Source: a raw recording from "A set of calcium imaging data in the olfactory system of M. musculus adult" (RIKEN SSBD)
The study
In vivo two-photon GCaMP imaging of the adult mouse olfactory system (sensory neuron cell bodies, their axon terminals in glomeruli, and mitral/tufted cells), comparing activity during nasal airflow and during odors.

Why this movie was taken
It is one of several running-wheel recordings, scanned as narrow strips at about 28 Hz to follow single sniff cycles. The olfactory bulb expresses GCaMP6f (Thy1 line; brighter when calcium rises); the signal is inferred to be mitral/tufted cell dendrites in glomeruli. Awake natural breathing is inferred from the file name, although the archive title says artificial sniffing. No odor is listed, and there is no breathing trace, so sniff times are unknown. Both panels show the same 509 x 24 µm strip (0.66 µm per displayed pixel). Top: gray fluorescence, fixed contrast, lightly smoothed. Bottom: dF/F against the mean of the whole movie, not a resting baseline (5 µm blur, offset not subtracted): black no change, red +30%, yellow +80%, white +150% or more, blue -25%, cyan -50%. 424 frames, 0.035 s apart, cover 60.0 to 75.0 s of a 480 s recording. Motion and bleaching are uncorrected, so shifts can mimic signal. The excerpt was not chosen for its content.

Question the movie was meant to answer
Does calcium signal in the strip vary over time in a mouse on a running wheel with no listed odor, and if so, when and where?

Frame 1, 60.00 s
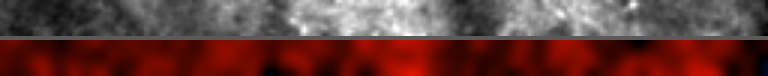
Mitral and tufted cells, the output neurons of the olfactory bulb, are at work here, and the GCaMP6f signal probably comes from their dendritic tufts inside glomeruli. Each glomerulus collects axons from sensory neurons sharing one odorant receptor. Those axons release glutamate onto the tufts, and local interneurons shape the resulting excitation and calcium entry. The strip crosses two brightly labelled stretches of neuropil, the larger roughly 100 µm wide and so glomerulus-sized, separated by a dimmer gap that may be periglomerular cells or a vessel. Brightness itself reflects both indicator content and calcium.

In other work, sensory neurons respond to airflow pressure as well as odor, so breathing alone can drive these tufts rhythmically. The recording asks whether such fluctuations appear without a listed odor, at a frame rate fast enough for single sniffs, although GCaMP6f's decay would blur rapid sniffing.

At this moment the tufts look mildly active together: dF/F lies modestly above the movie mean along most of the strip, strongest within the larger bright neuropil and near one end. That breadth could reflect a shared inhalation-driven input, but less bleaching early on or a small focus shift would look similar. One frame cannot separate these, nor define rest.

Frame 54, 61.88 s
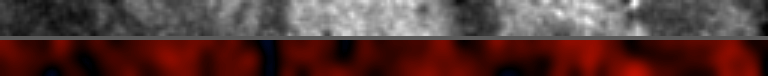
The tufts pass through a strong shared round of excitation, which the larger bright territory joins least and leaves first, then fluctuate separately and rise together again more weakly. By 60.32 s this glomerulus-sized territory has fallen slightly below the movie mean, while neuropil on both sides stays above it. Between 60.39 and 60.57 s the dimmer neuropil flanking it, the smaller bright territory and the end neuropil beyond that each reach an average of 30-37%, but the larger one only about 17%. The larger one is back at the mean by 60.60 s, when the smaller and end territories are still near 25%. By 60.85 s calcium is about 20% below the mean in the bright and end territories.

These differences stop at territory borders, which suggests that each set of tufts has an input of its own strength and timing. Reduced sensory drive, local inhibition or both could set the larger one apart, and the signal cannot tell them apart. Smaller, staggered rises follow: the smaller and end territories reach 13-17% near 61.35 s, and the larger one about 12% at 61.70 s while its neighbours are near the mean. From 61.81 s every territory is modestly raised.

These returns make steady bleaching an unlikely cause of the first elevation. Breathing could pace the changes, but no rhythm is established yet.

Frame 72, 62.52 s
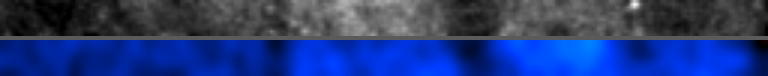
A broad rise continues in every territory, becomes strongest in two dimmer ones, and then calcium appears to fall along the whole strip. The smaller, larger and end territories climb to 18-25% by 61.95-62.02 s. The tufts flanking the larger bright territory, on the side away from the smaller one, go on rising to about 33% at 62.20 s. The end neuropil beyond the smaller territory is then near 25%, while the two bright territories have eased to 12-14%. The flank's strong rise stops sharply at the narrow dark band along the larger territory's border, as expected if tufts sharing a glomerular input are recruited together.

Between 62.30 and 62.41 s every territory drops below the mean, and by 62.52 s the smaller bright one is lowest, 28% below. The shared timing probably reflects withdrawal of common excitation, perhaps as an inhalation-driven input ends, with local inhibition possibly helping. GCaMP6f can decay over a few hundred milliseconds, but so abrupt and broad a fall, with bright landmarks also dimming, could include a focus shift as the mouse moves.

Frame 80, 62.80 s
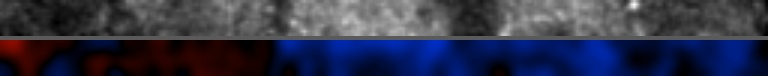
Calcium begins to recover from the shared trough, with the glomerular territories coming back at different times. The dim neuropil at the strip's end farthest from the smaller bright territory returns first, to the movie mean by about 62.66-62.70 s. The smaller bright territory, 28% below the mean at 62.52-62.55 s, has regained about two thirds of its loss by 62.70 s, and the end territory beside it recovers in parallel. The larger one recovers less and dips again to 21% below at 62.77 s.

Between 62.77 and 62.80 s the dimmer tufts flanking the larger territory switch from 11% below the mean to slightly above it, again only up to the narrow dark band at its border. This is the territory that dominated the 62.20 s rise, so it probably receives its own sensory drive, perhaps at a new inhalation. One frame is weak evidence, however, and the step is small. The staggered recovery is harder to explain by a uniform focus shift alone, although uneven tissue movement could still contribute.

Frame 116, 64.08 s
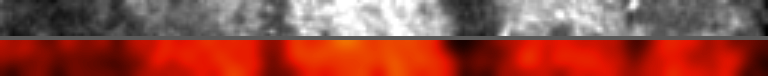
The tufts go through one full rise and fall, then begin a second, stronger rise that again involves every glomerular territory. The larger bright territory and the end neuropil beyond the smaller one reach 12-14% by 63.01 s, while the smaller one is still near the mean. By 63.23 s all are elevated, by 11-25%. By 63.44 s they have fallen to or slightly below the mean, and the larger territory and the flank reach about 15% below at 63.58 s. The flank then starts up first, at 63.79 s, and the smaller territory overtakes it at 63.87 s. The larger one follows, reaching an average of 39% at 64.08 s with the others near 27-30%. The end territory is last, still near the mean at 63.90 s.

Shared excitation, probably breathing-driven sensory input, could recruit them together, but the changing leader weakens my earlier idea of fixed glomerular phases. Local inhibition or varying input strength may shift the order. The dim gap rises about a third as much. Landmarks stay in place, and the staggered order argues against a uniform brightness artifact. The rises near 62.1, 63.2 and 64.1 s are about a second apart, but without a breathing trace they cannot be assigned to sniffs.

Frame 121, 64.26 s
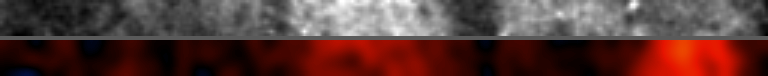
The shared excitation ends unevenly: calcium falls in most territories, but tufts in the neuropil beyond the smaller bright territory stay active. The dimmer flank and the smaller territory sink from about 30% to near the movie mean by 64.22-64.26 s. The larger territory drops fastest, from 39% to 17% by 64.18 s, then holds there. The end territory instead climbs slightly, from 27% to about 31% at 64.15 s with a core near 40%, and stays close to 30%, with a sharp border against its falling neighbour.

This end territory probably belongs to a separate glomerulus whose sensory input arrives later, or whose tufts receive less local inhibition; the signal cannot distinguish these. It was also the last to join, crossing half its peak 0.1-0.2 s after the others, so its whole response looks delayed and not merely prolonged. Slow indicator decay alone would not explain a small rise followed by a plateau. Opposite trends in adjacent neuropil, with landmarks in place, also make a uniform focus shift an unlikely explanation for this fall.

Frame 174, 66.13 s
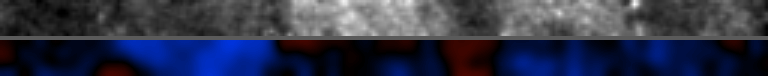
The tufts leave the strongly shared activity and enter a quieter stretch, with small, local calcium fluctuations. By 64.57 s the end territory has lost its late response, and nearly all the neuropil lies slightly below the movie mean. By 64.89 s most of it is back near the mean, though the end territory sinks to about 15% below at 65.00 s.

The larger bright territory then responds almost alone, in two pulses: about 17% at 65.25 s and 21% at 65.43 s, with the smaller and end territories below the mean. It is back at the mean by 65.53 s. Its tufts probably received a glomerulus-specific input, or escaped inhibition that held the others down. The two pulses lie 0.2 s apart, closer than the earlier broad rises. The flank sinks furthest, to about 16% below the mean at 66.10 s, while the larger territory is slightly up again. Landmarks at the larger territory's border begin to vanish just then, so a tissue shift may contribute to this last change.

No broad, strong rise occurs near 65.1 s or anywhere else in this stretch, which weakens the suggested one-second spacing. Weaker or slower sniffing could explain the lull, but breathing was not recorded.

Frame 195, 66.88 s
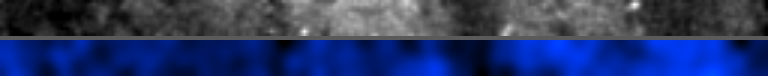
The quiet spell ends as one glomerular territory, the dimmer flank beside the larger bright one, is recruited strongly and briefly. Its tufts begin about 15% below the movie mean, pass it by 66.35 s, jump from 6% to 34% between 66.42 and 66.49 s, and average 30-36% until 66.63 s with a core above 40%. The rise fills a glomerulus-sized block, roughly 85 µm wide, with a sharp edge toward the larger territory. The other tufts rise only modestly, to 11-17% at 66.63-66.67 s. A common input, perhaps an inhalation, probably reached all of them, with this glomerulus's sensory axons driving its tufts hardest. The same territory dominated at 62.20 s, so its strong responses recur, though not in every broad rise.

The tissue was also displaced: from about 66.1 to 66.7 s landmarks at the larger territory's border were missing and its edge spread into the dim gap. The flank stayed low for the first 0.2 s of that shift, so movement alone does not explain its jump. The flank loses most of its response by 66.74 s, and by 66.88 s the whole strip is 10-21% below the mean, the end territory furthest. The landmarks are returning then, so excitation has probably ended, but the returning plane may deepen this drop.

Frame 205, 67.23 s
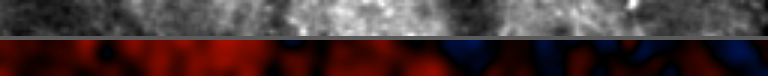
The tufts sit in a shared trough for about 0.3 s, then excitation returns along the strip almost at once. Calcium signal sinks further to 66.95-66.99 s, with the smaller bright territory and the end territory nearly 30% below the movie mean. The dimmer flank recovers about half its loss by 67.13 s, while the larger and end territories stay near 20% below. Between 67.16 and 67.23 s every glomerular territory jumps by more than 20 percentage points: the flank to 14% above the mean, the larger one to 7%, the smaller and end ones only back to the mean.

Such a step within two frames is fast but possible for GCaMP6f, and probably marks synchronous sensory input, perhaps a new inhalation. The dim gap joins the jump at about a third of its size, so the gap alone does not exclude a brightness or focus change. The flank's lead one frame earlier, when it is already above the mean and the others are still low, fits glomerular input better. Fine texture is less like its usual pattern in the trough and recovers by 67.23 s, so movement may exaggerate the jump.

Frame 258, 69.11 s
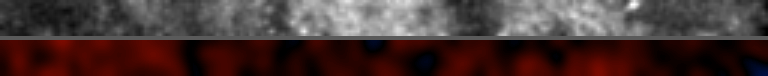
After the synchronous rise at 67.23 s, calcium falls in every territory, and the dimmer flank beside the larger bright territory stays low longest. By 67.70 s all are 13-19% below the movie mean. The others return close to the mean by 67.80 s, but the flank is still 16% below at 67.87 s and recovers only by 67.94 s. The larger territory is slightly above the mean at 68.16 s while the smaller one remains just below, and a weak elevation of up to 10% is broad at 68.30-68.48 s. The smaller territory then dips first, at 68.55 s, and the larger one later, at 68.72 s.

At 68.79-68.83 s the flank leads again, reaching 12-16% with a sharp edge at its border, before a broad but weak rise of 6-14% at 68.97 s. By 69.11 s all territories are slightly above the mean. The flank's repeated, bounded swings suggest a glomerulus with strongly modulated sensory drive, perhaps sharpened by local inhibition. Landmarks beside the larger territory persist through trough and recovery, so focus shift is an unlikely main cause. The weak rises here are irregularly spaced and do not establish a breathing rhythm.

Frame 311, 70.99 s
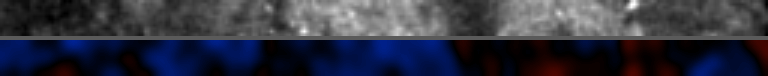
Activity becomes dominated by the smaller bright territory, which responds twice with little matching response elsewhere. From 69.15 to 69.36 s its tufts hold at 13-21% above the movie mean, with a sharp border against the end territory, which stays near or below the mean. By 69.43 s only the larger territory is clearly raised, at about 10%. It falls to nearly 20% below by 69.79 s, with the flank and the end territory also low, while the smaller one is still slightly above at 69.75 s. It joins a shared low state at 70.00 s, and again near 70.4 s.

At 70.60 s the flank and the smaller territory rise together to 12%. The flank subsides, while the smaller territory reaches 27% at 70.67 s, with a core near 38% and a half-maximum width of about 65 µm. As it decays, the end territory peaks at 17% at 70.78 s. By 70.99 s all are near or slightly below the mean. A broad input, perhaps an inhalation, probably coincided with strong sensory drive or weaker inhibition in the smaller glomerulus and reached the end one later. Landmarks stay put, so lateral movement is an unlikely cause. The dominant territory therefore changes between events.

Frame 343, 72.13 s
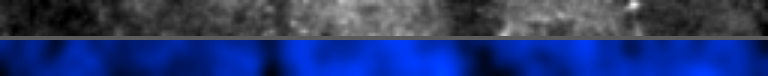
The tufts go through one complete shared cycle of excitation, in which the glomerular territories join at different times, and then calcium falls along the whole strip. From a slightly low state at 71.17 s, the larger bright territory and the end territory rise first, to about 10% above the movie mean by 71.38 s, while the smaller one stays near it. By 71.56 s the elevation is broad, at 11-16%. This repeats the order seen near 63.0 s, so some relative timing may recur even though the leader varies.

All territories are back slightly below the mean at 71.67 s. The flank alone then makes a second, small rise, to about 9% at 71.74 s, with a sharp edge against the larger territory. Its tufts probably receive an extra input, or inhibition there is weaker. Nearly everything is at the mean by 71.95 s, then about 13-21% below by 72.13 s, deepest in the larger territory. Excitation has probably been withdrawn. Landmarks stay put, but dimmer landmarks leave a small focus shift possible.

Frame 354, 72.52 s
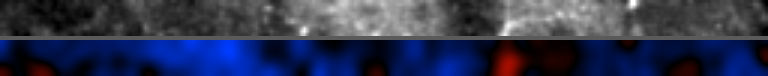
The tufts stay in their shared low state for most of this interval, broken by one brief partial recovery, and a new round of excitation is at best beginning by 72.52 s. After a trough near 20% below the mean at 72.16 s, the smaller bright territory touches the mean at 72.23-72.27 s while the end one comes within 6-7% of it. Both then sink again. The larger one is still about 20% below at 72.38 s and comes within 7% of the mean only by 72.52 s, as the smaller and end territories also lift. The flank recovers least and stays 16% below. Sensory drive is probably weak here, with the final recovery perhaps marking its return, but one frame cannot establish that.

The strongest local rise, about 20%, sits where the smaller territory meets the dim gap, on the thick end of a curved process, probably a dendrite. That process sharpens at 72.38 s as bright points strengthen at the larger territory's far border. Such simultaneous sharpening suggests a focus shift brought these structures into plane, so this spot is weak evidence for dendritic calcium entry.

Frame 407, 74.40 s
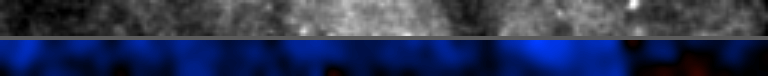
The tufts go through several rounds of excitation, each recruiting a different set of glomeruli, while the flank mostly stays low. At 72.84 s every territory is up, the end one most, at about 20% with a core near 30%, which supports the return of drive suspected at 72.52 s. By 73.16 s most neuropil is back near the movie mean after a small flicker, and by 73.48 s the whole strip is low, with the smaller and end territories about 22% below. The end territory then leads alone, reaching 15% at 73.62 s, and as it falls the two bright territories rise, to 12% and 19% at 73.79 s. A weaker rise follows at 73.97 s. By 74.3 s nearly all are low again, the flank about 20% below.

Inhalations could drive these rounds, with weaker input or stronger inhibition holding the flank below the mean from 72.91 s onward. The curved process fades between 72.52 and 72.84 s, which suggests that tissue moved during the first recovery. After that the border points keep much the same brightness through later rises and falls, so they seem faint at the peaks mainly because the surrounding neuropil brightens. The handover between adjacent territories also favors genuine glomerular change.

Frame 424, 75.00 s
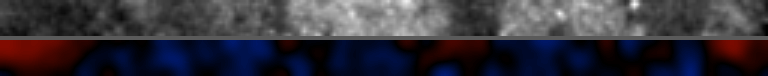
The tufts go through one last shared round of excitation, this time including the flank that stayed low at 73.76 s. The end territory leads, about 12-13% above the movie mean from 74.43 to 74.50 s while the flank is still low. By 74.61 s every territory is up 17-20%, with the dim gap rising about a third as much. The rise persists unevenly through 74.89 s, with the end territory peaking at 23% at 74.75 s, then the territories return to or slightly below the mean by 75.00 s.

Shared sensory drive probably recruits them, with the end glomerulus receiving it earlier or more effectively. The larger recent rises, near 72.84, 73.79 and 74.61 s, are 0.8-0.95 s apart, but weaker ones fall between them, so the spacing is not a clean rhythm. Head-fixed awake mice on a wheel sniffed at rates clustering near 1.25 and 3.15 Hz in other work [PMC3610170], so slow single breaths remain possible for some rises, as does drive that waxes and wanes over several faster sniffs. Landmarks at the larger territory's border persist through this rise, so focus shift is unlikely to be its main source. Overall, calcium appears to vary without a listed odor, sometimes broadly and sometimes glomerulus by glomerulus, but its link to breathing remains untested.

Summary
Mitral and tufted cells carry the olfactory bulb's output. Their dendritic tufts receive glutamate from sensory axons in glomeruli, where local interneurons shape the response. The GCaMP6f signal here is probably calcium in those tufts.

The strip contains four clear glomerulus-sized territories, each fluctuating as a unit, that alternated between shared and separate activity. Broad rises came near 60.5, 62.1, 63.2 and 64.1 s, the last averaging 39% above the movie mean in the larger bright territory. A quieter stretch followed, in which the larger territory pulsed alone. The dimmer flank then rose to 30-36% at 66.5-66.6 s, and the whole strip was low by 66.88 s, deepest at 66.95-66.99 s. A near-synchronous recovery came at 67.16-67.23 s. The smaller bright territory responded nearly alone at 69.15-69.36 s and led at 70.67 s, and shared rounds appeared near 71.5, 72.84 and 74.6 s, with partial ones between the last two.

Common sensory drive, possibly from nasal airflow, probably recruits the territories together, while input strength and inhibition set each one's share. Centrifugal cholinergic input also sustains resting glomerular activity in awake mice [PMC13116878] and could contribute. The tissue shifted clearly near 66.1-66.7 s and again near 72.5 s; elsewhere landmarks were mostly stable.

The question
The movie answers partly. Signal varies over time without a listed odor: the strip is raised at 60.5 and 64.08 s and low at 62.55, 66.95 and 72.16 s, while 75.00 s is close to the mean. Variation is also local, in the larger territory at 65.2-65.45 s, the flank at 66.5-66.6 and 68.8 s, the smaller territory at 69.15-69.36 and 70.67 s, and the end one at 73.62 s. The dim gap follows the broad rises at about a third to two thirds of their size, so it is not a silent reference. Out-of-focus light could add signal there and the unsubtracted offset could shrink it. Borders and differing order between territories are the better evidence against a uniform artifact.

How much is calcium remains uncertain, because motion is uncorrected and signal changed during the two shifts. Without breathing or wheel traces, neither sniffing nor running can be assigned as the cause, and ambient odor cannot be excluded.

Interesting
1. The leading glomerulus changes between shared rises: the flank at 60.39 s, the larger and end territories at 63.0 and 71.4 s, the end territory at 74.45 s. Sniff strength or inhibition may reset relative timing. Confidence is moderate that the order varies, low about why. Record many cycles with a nasal pressure sensor and motion correction.

2. Neighbouring territories can part ways sharply. The end territory held about 30% at 64.15-64.26 s while its neighbour fell, having also joined 0.1-0.2 s late, and the flank stayed below the mean from 72.91 s to 74.50 s while others rose and fell. This could reflect receptor-specific drive or inhibition between glomeruli. Confidence is moderate. Image sensory axon terminals and tufts together, then silence local interneurons.

3. Larger rises often came 0.8-1.1 s apart, but the repetition is no stronger than slow random fluctuation would give in 15 s. A faint ripple of about 2% at 4.5-7 Hz rides on them, shared by most territories and, more weakly, the dim gap. Awake mice sniff anywhere from 2 to 12 Hz [PMC7378796], so it could be sniffing, but brain movement during running is equally possible. Confidence is moderate that the ripple exists, low about its cause. Compare spectra of calcium, breathing, wheel speed and a calcium-insensitive red label, then block the nostril.

